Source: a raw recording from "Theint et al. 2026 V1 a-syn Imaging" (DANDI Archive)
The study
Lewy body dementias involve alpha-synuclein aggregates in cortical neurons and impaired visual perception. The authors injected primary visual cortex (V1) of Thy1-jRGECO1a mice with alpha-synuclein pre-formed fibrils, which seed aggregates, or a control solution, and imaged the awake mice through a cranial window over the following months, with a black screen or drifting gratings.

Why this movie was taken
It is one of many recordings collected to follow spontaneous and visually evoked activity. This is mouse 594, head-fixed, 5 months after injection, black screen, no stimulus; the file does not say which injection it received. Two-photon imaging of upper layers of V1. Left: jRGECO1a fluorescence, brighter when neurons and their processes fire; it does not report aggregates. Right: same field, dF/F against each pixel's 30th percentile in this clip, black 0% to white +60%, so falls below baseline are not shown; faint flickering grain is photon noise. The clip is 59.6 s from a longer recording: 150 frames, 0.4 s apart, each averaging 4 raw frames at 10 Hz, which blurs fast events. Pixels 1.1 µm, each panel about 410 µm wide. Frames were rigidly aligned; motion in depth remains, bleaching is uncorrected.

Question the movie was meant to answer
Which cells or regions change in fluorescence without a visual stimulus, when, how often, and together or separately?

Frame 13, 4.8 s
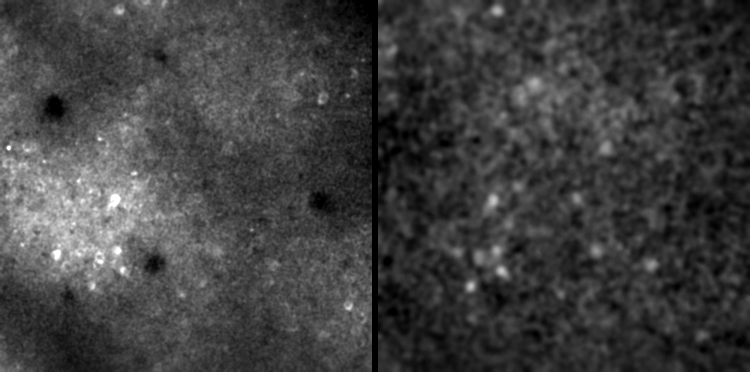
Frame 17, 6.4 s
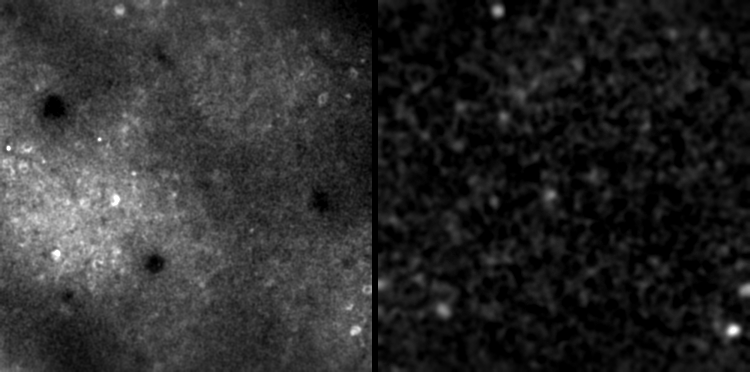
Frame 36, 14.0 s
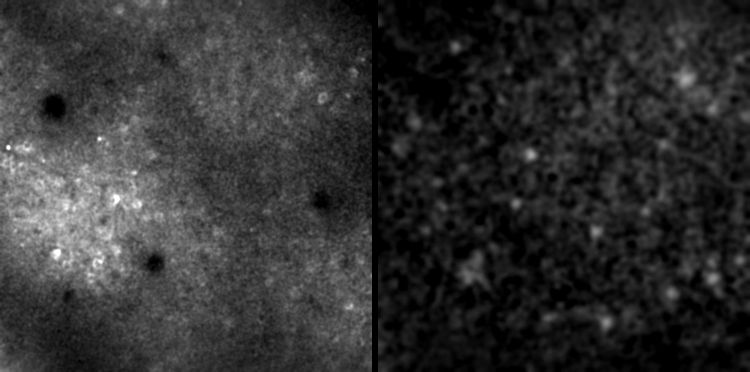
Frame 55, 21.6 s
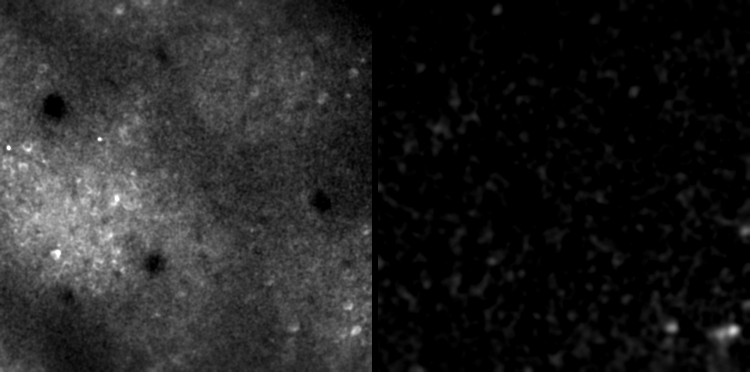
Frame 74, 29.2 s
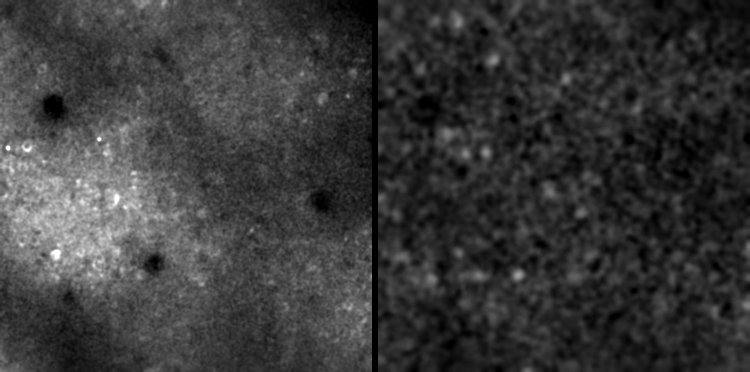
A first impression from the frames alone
Neuropil quiets or recovers unevenly across the patch, and the part left active changes from swing to swing. Frames show: at 23.6 and 54.4 s the upper and left tissue keeps above-baseline signal while the lower right is almost empty. At 35.6 s the remnant is at the left. At 44.8 s it is reversed, with the left dark and the right still active. At 1.6 s the upper part is raised and the lower part is not. Inference: the swings may be fronts or travelling waves crossing about 0.4 mm from varying directions, or two or more input domains switching off at different moments, rather than one uniform signal. The notes mention uneven recovery but not that its direction varies. A fixed tilt of the imaging plane or fixed vessel shading should favour the same side each time unless the motion itself reverses. The nearly horizontal boundary at 1.6 s is the least secure, because it lies along image rows and could come from line-by-line scanning.

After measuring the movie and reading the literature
Background brain signal dims in shifting patches
In an awake mouse, the diffuse calcium glow between visual-cortex neurons rises and falls mostly together, but a smaller patchy part leaves a different side brighter in different dips (13 of 13 dips were uneven), weakly follows nearby cell firing, and shows no slow wave that this recording could detect.

The first reader saw something real. When the diffuse glow between neurons fades in this awake mouse, the fade is uneven, and the part left brightest differs between dips. In the fluorescence itself, with active cell bodies masked, the bright side is the top at 1.6 s, upper left at 23.6 s, lower left at 35.6 s, right at 44.8 s and weakly upper left at 54.4 s. All 13 dips counted are uneven beyond noise, and their maps are on average unrelated (mean r -0.03), though two of the named ones resemble each other.

The scale matters. One shared signal carries 88% of the variance between tiles; the uneven part has an SD of 1.9% against 5.0%. It is present throughout and little stronger during falls. The displayed panel cuts at a baseline, so a few percent become "dark" versus "active".

Is it neural? Probably, but the cause is not proven. Neuropil near a flaring cell is brighter than far neuropil for 71 of 106 cells, and still for 68 of 106 when the ring starts beyond the cell's halo; 35 of 106 go the other way. Near the cell all six movies exceed chance, at the widest ring only four of six. Stable bright specks barely follow the whole-field swings, whereas an imposed optical loss would make them do so; for the local patches this test is imprecise here and allows a minor optical share in another movie. Depth motion and blood were not measurable. Sideways motion explains at most 7%.

Is it a wave? Not one this recording can show. A lag model free to change direction does no better than shifted data in any of six movies, though it finds injected waves of 0.6 s/mm or slower. Faster waves are hidden by the 0.4 s averaging. Fall and recovery patterns are unrelated overall, with individual movies leaning either way. Against fully independent patches, there is a small constant top-first lag, close to what I infer for raster scanning but of opposite sign in this mouse's other sessions. I leave it open.

The unevenness appears in all five other movies, with and without gratings, in three mice (85 of 85 dips in total). Injection group is unknown, so nothing follows about pathology.

The source paper could not be opened. The nearest opened work, a 2017 study of V1 neuropil, already reports high coherence declining gently over 200 µm and infers greater heterogeneity in quiet wakefulness. Varied wave directions in awake cortex are published at larger scale. What is left is the dip-by-dip change of side within 0.4 mm, a modest extension.

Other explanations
1. Fronts or waves from varying directions, slow enough to see at 0.4 s: about 7%. A lag model free to change direction every 6 frames explains 9.3% of the residual against 8.8% for shifted data (p 0.40 in main; 0 of 6 movies below 0.05). It finds injected waves of 0.6 s/mm in 85% and 1 s/mm in 100% of runs, but 0.3 s/mm in 20%, so waves faster than about 2-3 mm/s are not excluded. Fall and recovery gradients are unrelated overall (86 dips including one counted twice, mean cosine 0.02, 40 negative). Single movies differ: rec_16236058 leans parallel (11 of 14, mean 0.47), rec_16236055 leans opposed (10 of 16, mean -0.27).
2. Small constant top-first lag. This came out against pure independent patches: a constant-direction lag beats its null in main (2.2% vs 1.0%) and rec_16236055 (5.6% vs 2.0%). In main it is 0.30 s/mm along rows (CI 0.18-0.44); a 10 Hz raster over about 0.42 mm would give about 0.24 (inference). Sign reverses in the same mouse's other sessions (-0.19, -0.40), which scan order explains only if display orientation differs. Unsettled, and tiny. It cannot make frame 5, whose top-bottom difference persists over frames 4-6 (picture); main is not row-locked (same-row r 0.16, same-column 0.19), though rec_16236055 partly is (0.41 vs 0.09).
3. Depth motion, warp, blood or illumination as main cause: about 12%. Puncta and soma coupling argue against; see above for the gaps.
4. Two or more sharply bounded domains: about 5%. Smooth correlation decay and several comparable components (26, 22, 19%) do not favour it.
5. Photon noise or display threshold: excluded as source, but the 30th-percentile cut exaggerates the look.
6. Processing: 4-frame averaging blurs timing and hides fast fronts; averaging, resizing, 1 px smoothing and rigid shifts of at most 1 raw px cannot readily make 0.1-0.2 mm patches (inference).

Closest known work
PMC5519560 (opened; nearest): two-photon imaging of mouse V1 layer 2/3 neuropil. Same: highly coherent neuropil whose correlation declines gently with distance (about 11% by 200 µm; 15% in awake mice comparing <60 with 180-210 µm), inferred greater heterogeneity in quiet wakefulness, neuropil correlated with nearby cells. Ours falls 0.92 to 0.81 over a similar distance. Differs: OGB/GCaMP6s, grating-trial noise correlations, no per-swing direction in passages read. Left as new: only the dip-by-dip change of side within 0.4 mm, in jRGECO1a.
PMC10015011 (opened): voltage imaging of awake mouse cortex; broader wave directions and more local sources, sinks and saddles in wakefulness, local speeds near 3 mm/s. Differs: hemisphere scale, fast voltage signal; such speeds are at or beyond our limit.
PMC8632658 (opened): states that spontaneous cortical waves exist; no comparable neuropil gradient in passages read.
PMC7927916 (abstract only): locally modulated On/Off cortical state fluctuations in spiking during attention.

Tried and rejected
Changing-direction lag model (no better than shifts; positive controls); amplitude-tilt model (not above null in main); preferred direction at dips (none by event; R 0.40 by frame); opposed fall and recovery gradients (none overall, mixed by movie); in-plane motion; multiplicative optical loss (puncta; 3 of 6 movies testable); cell halo as source of soma coupling (wider rings); residual somata (tile medians give residual r 0.94). Constant-direction lag is detected but small and could be scan timing. The earlier near +0.63% / far -0.18% soma comparison has a negative far value partly because the field mean was removed, so a check replaces it with near minus far per soma. A check failed on indexing and was rerun as a check.

